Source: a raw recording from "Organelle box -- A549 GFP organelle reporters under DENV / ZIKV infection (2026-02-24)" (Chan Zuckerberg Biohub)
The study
Live human A549 lung adenocarcinoma cells, each well carrying one GFP-tagged organelle marker, are imaged in 3D every 6 h on a spinning-disk confocal, in two uninfected replicate wells and in wells given dengue or Zika virus.

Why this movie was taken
It is one of nine dengue fields (well C2) with the TOMM70 marker; Zika (D2) and uninfected (A2, B2) fields serve for comparison. It was not chosen for what it shows and may be uneventful. Left panel: GFP-TOMM70, mitochondrial outer membrane, in grey, a maximum projection that may not span the cells' whole depth; gamma 0.7, fixed contrast, brightest parts may saturate. Right panel: the same field in label-free phase, one plane. 0.352 µm per pixel. Only 4 frames, at 0, 6, 12 and 18 h after the first; filming began a few hours after virus was added (exact time and dose not given). No channel reports which cells are infected. Cells can move, divide or detach unseen between frames. No correction for bleaching, drift or focus. Fields of one well may overlap and are not independent replicates.

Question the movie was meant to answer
Do the amount, shape or arrangement of mitochondria, or the cells' number and appearance, change over 18 h in a dengue-exposed well, and if so how?

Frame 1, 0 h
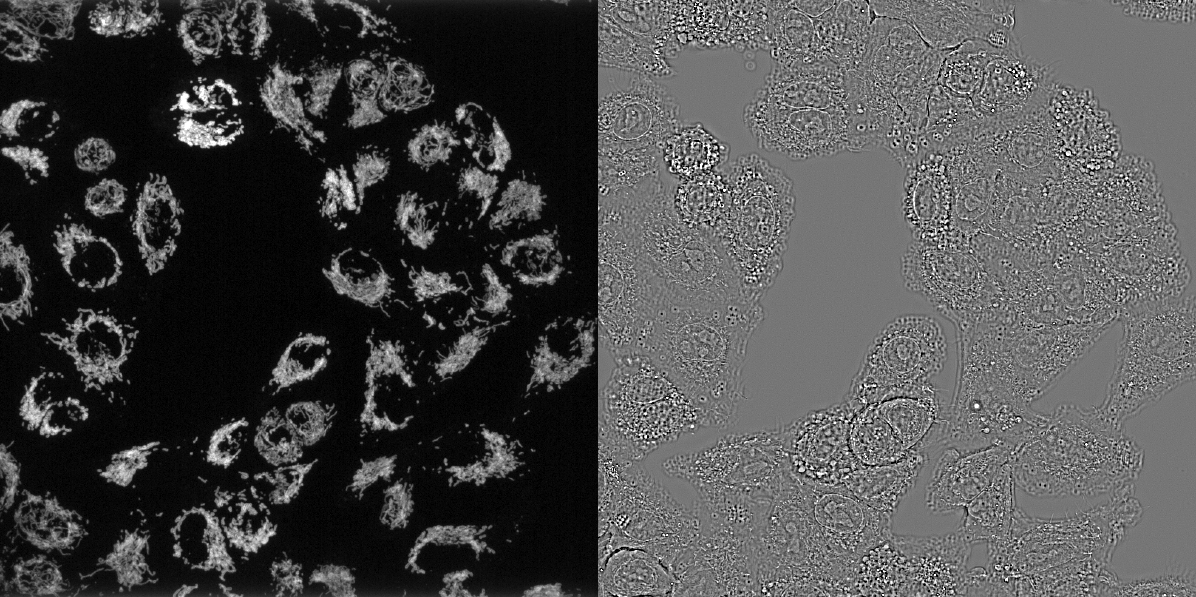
These A549 cells, lung epithelial-type tumour cells, each keep a mitochondrial network that fuses, divides and moves along microtubules. GFP-TOMM70 marks its outer membrane, where TOMM70 receives chaperone-bound precursor proteins for import; in other work it also helps relay MAVS antiviral signalling (PMC7583919). Dengue replicates on ER membranes, and its effect on mitochondria is disputed: some studies report elongation through reduced DRP1-driven fission, while work in A549 cells found impaired fusion through mitofusin cleavage (PMC4696832). The experiment asks whether either appears, and whether cells are lost. Virus was added hours ago, so this is an early reference rather than a pre-infection baseline.

The cells are mostly attached and well spread, forming patches of epithelium around open substrate. Mitochondria gather around the nuclei as rings or one-sided caps of mixed tubules and short rods, while the thin cytoplasm visible in phase extends well beyond them. Beside the gap, two abutting nuclei, in one binucleate cell or two recent daughters, carry much brighter, thicker, clumped mitochondria; this probably reflects high tag expression, although stress or infection is possible. At the gap's lower edge, two matching cells with dim mitochondria share one domed outline, probably just after division.

Several cells, many at free edges, are already crowded with round vesicles or blisters, including two small, compact cells with mitochondria wrapped tightly around them. This roughness therefore belongs to the starting state. The layer shows no widespread rounding or fragmentation, and nothing here identifies infected cells.

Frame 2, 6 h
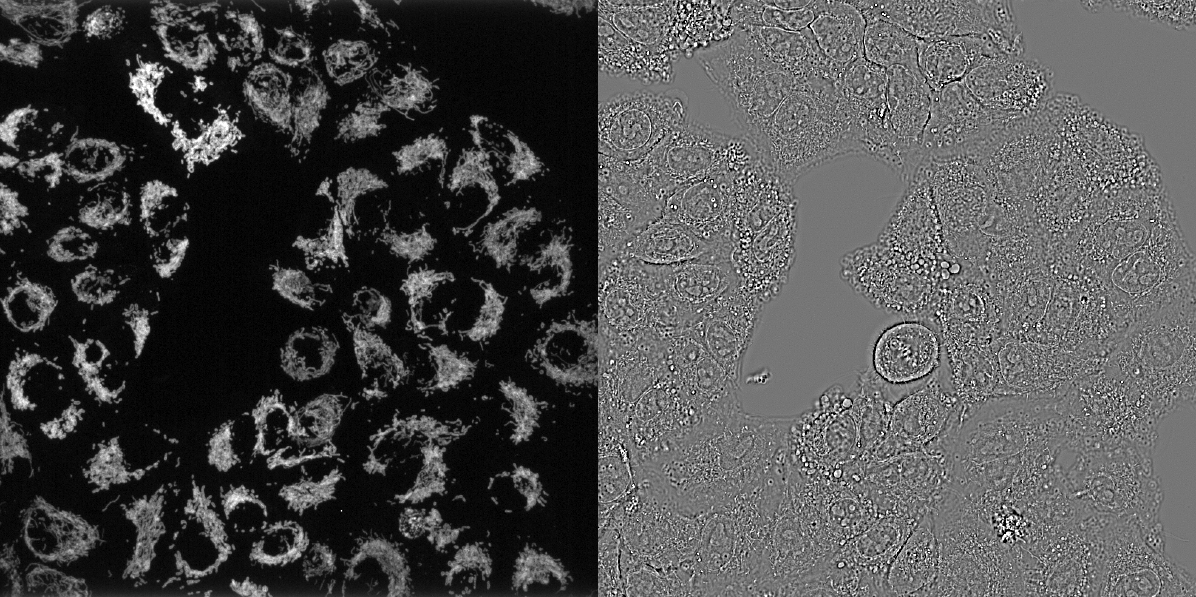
The cells are closing the gaps rather than dying back. The central opening has lost about a third of its area and the lower ones have largely filled, and there appear to be more cells, which fits spreading, migration and division between frames. One cell at the gap edge has rounded up, with its mitochondria in a ring around a clear, textured centre. It is probably in mitosis, when mitochondria are excluded from the spindle region, although detachment is possible. The domed pair beside it has flattened, as expected of daughters spreading after division.

Most cells still have perinuclear caps or rings of mixed tubules and rods, so no layer-wide elongation or fragmentation is evident. The bright mitochondria now form two main masses on either side of two neighbouring nuclei, so they probably belong to two spreading cells, or to one binucleate cell; the cells' survival makes irreversible injury less likely. The two compact, vesicle-covered neighbours appear to have been replaced by flat, smooth cells, consistent with recent daughters or late spreading.

Lower in the patch, a small, coarse-textured body about 12 µm across with punctate TOMM70 is probably a dying cell. Gap-edge cells contain prominent round vesicles, but the one at the lower edge was already rimmed with them at 0 h, so this is not clearly a new response. Neither finding can be assigned to dengue.

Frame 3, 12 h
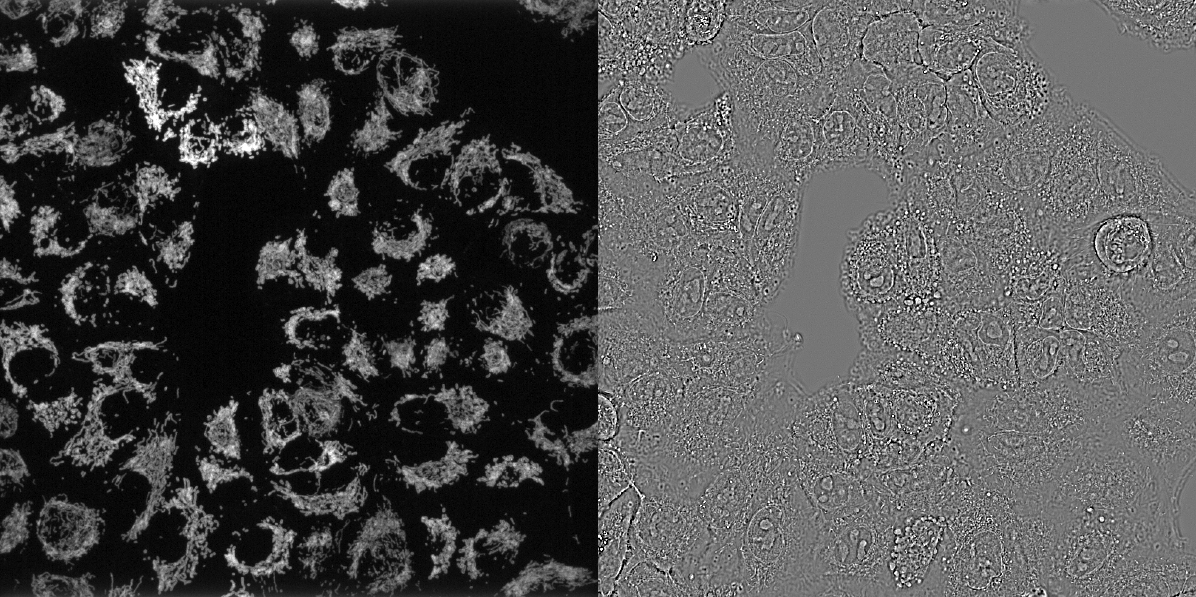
The layer is still closing its gaps and producing cells: the central opening has lost nearly half of its remaining area and is now a narrow slot, and the margin beside the outer gap has advanced. The rounded cell at the gap edge has been replaced by flat cells. This fits completed mitosis better than detachment, although its daughters cannot be traced across six hours. Another cell, near the outer margin, has rounded with a dim mitochondrial ring around a textured centre, probably in mitosis; a second rounded cell with dim mitochondria is only partly within the field. In the patch between the central gap and the outer margin, several small, compact TOMM70 clusters include a closely matched pair, plausibly recent daughters sharing one cell's mitochondria.

Those clusters contain short, closely packed rods, while neighbours keep long tubules. The difference could follow division-linked fission or crowding, so it is not evidence of dengue-driven fragmentation. The strongly labelled mitochondria now form at least three territories around separate nuclei, so the bright cells have probably divided, again arguing against rapid death.

Vesicles are not simply accumulating: the cell at the gap's lower edge has lost its conspicuous rim, while cells on another side of the gap keep theirs. The coarse, punctate body has left its earlier place; a vesicle-covered cell now some 30 µm away is clearly larger and probably a different cell. Widespread cell loss is still absent.

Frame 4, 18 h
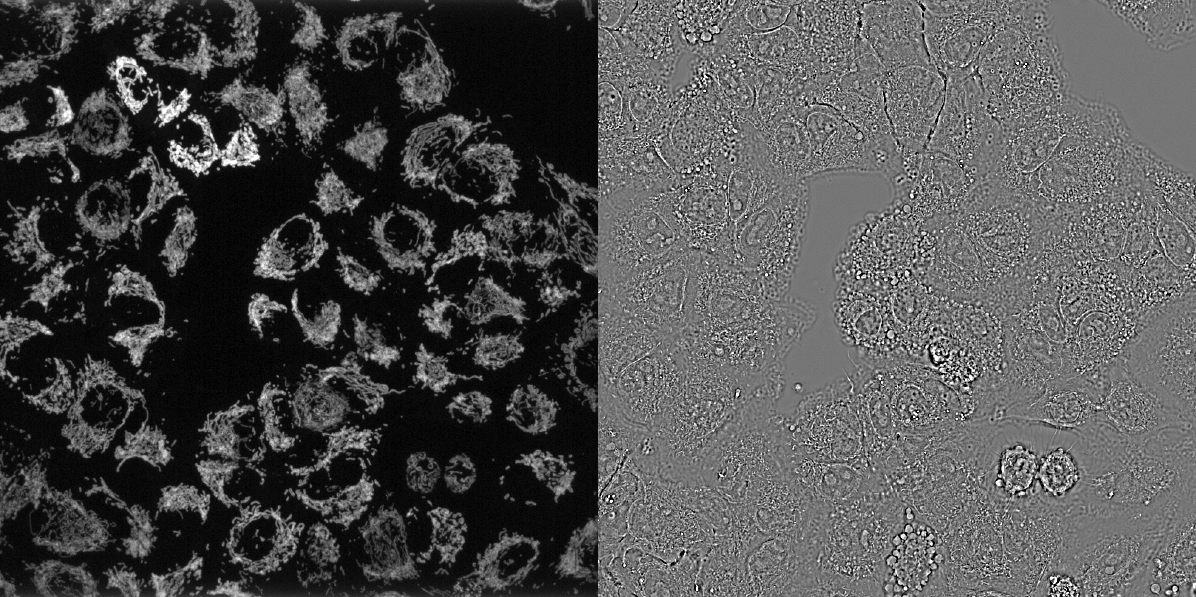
The layer is still growing rather than dying, so this dengue-exposed field ends with cells dividing and no general cytopathic effect. In the lower part of the patch, two small, rounded neighbours of matching size, with blebbed surfaces, each hold dim TOMM70 structures; they are most likely daughters late in cytokinesis that have shared out one cell's mitochondria. The cell rounded at 12 h has given way to flat cells, again fitting division. The outer margin has advanced. The central gap has lost another third or so of its area, but its edges moved at roughly half their earlier pace.

Most cells keep tubular rings or caps, and the earlier compact clusters are less evident, which fits temporary post-division compaction better than lasting fragmentation. The very bright mitochondria now form about five territories, probably a small family of sister cells that have inherited high tag expression.

Round vesicles crowd the cells along one side of the central gap, yet mitochondria there remain a mix of tubules and rods. A coarse, refractile body has appeared among these cells, and another lies at the border of the field; either may be a dying cell, so a few losses are possible. The vesicle-covered cell lower down persists with a more blistered outline. Uninfected wells of this experiment contain equally blistered cells, so this appearance is not a sign of dengue by itself.

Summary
A549 cells balance mitochondrial fusion, fission and microtubule-based transport, and they divide and spread into open substrate to extend their epithelial layer. At 0 h, patches of spread cells surround wide gaps, and their mitochondria, marked by TOMM70 on the outer membrane, form perinuclear rings or one-sided caps; several cells are already crowded with vesicles or blisters. By 6 h the lower gaps have largely filled. A rounded gap-edge cell, with mitochondria around a clear centre, has given way to flat cells at 12 h, when another has rounded near the outer margin. At 18 h two matching small, rounded cells are probably completing division. Open substrate falls from about 19% to 6% of the field, and the central gap from about 3,500 to 900 µm², with slower edge advance after 12 h. Compact mitochondrial clusters at 12 h are less evident by 18 h, and most cells retain tubular networks. A few coarse bodies may be dying cells, yet there is no widespread death.

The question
The movie answers partly. Nuclei rise from very roughly 57 to 73 by eye, with likely divisions at 6, 12 and 18 h, so cell loss does not dominate this field. Total TOMM70 signal rises by about a fifth, close to the growth in cell-covered area, so TOMM70 per covered area stays nearly constant; amount per cell was not measured. No sustained, layer-wide elongation, fragmentation or perinuclear collapse appears. Mitochondrial end density, a crude index of fragmentation, changes little and ends within the range of three uninfected fields, which also fill their gaps and contain mitotic cells, compact clusters and blistered cells. No feature here is thus clearly specific to dengue. The comparison is weak: the dengue fields examined began more crowded, each condition has very few wells, infected cells are unmarked, and a subtle, late or minority response could be missed. In A549 cells, earlier work found impaired fusion without significant cytotoxicity at 24 h of infection (PMC4696832), so an intact layer does not exclude infection.

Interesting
1. Very bright, clumped mitochondria start around two abutting nuclei at 0 h and occupy about five territories by 18 h. Daughters may inherit high tag expression, and excess TOMM70 may tether mitochondria. Similar bright cells occur in uninfected wells, so dengue is not needed to explain them, but the lineage and cause are uncertain. Frequent tracking and a low-expression or untagged control would test this.

2. Vesicle-covered cells are present from 0 h, often at free edges; one lower gap-edge cell loses its vesicles by 12 h, while others crowd one side of the central gap at 18 h, where closure has slowed. They could be lipid droplets, endosomes, lamellar-body-like organelles or surface blebs, perhaps a reversible state of cells that are not spreading. There is no steady field-wide increase, and uninfected wells show such cells too. Lipid, lysosome and membrane dyes with viral-antigen staining would help identify them.

3. Compact mitochondrial clusters at 12 h, including a matched pair, are less evident at 18 h. Networks may compact after division or under crowding, then reopen. The cluster count does rise and fall, but confidence in the cause is low because these cells cannot be followed and such clusters also occur in uninfected wells. Ten-minute imaging with a nuclear marker, and DRP1 inhibition after mitosis, could separate division-linked fission from crowding.

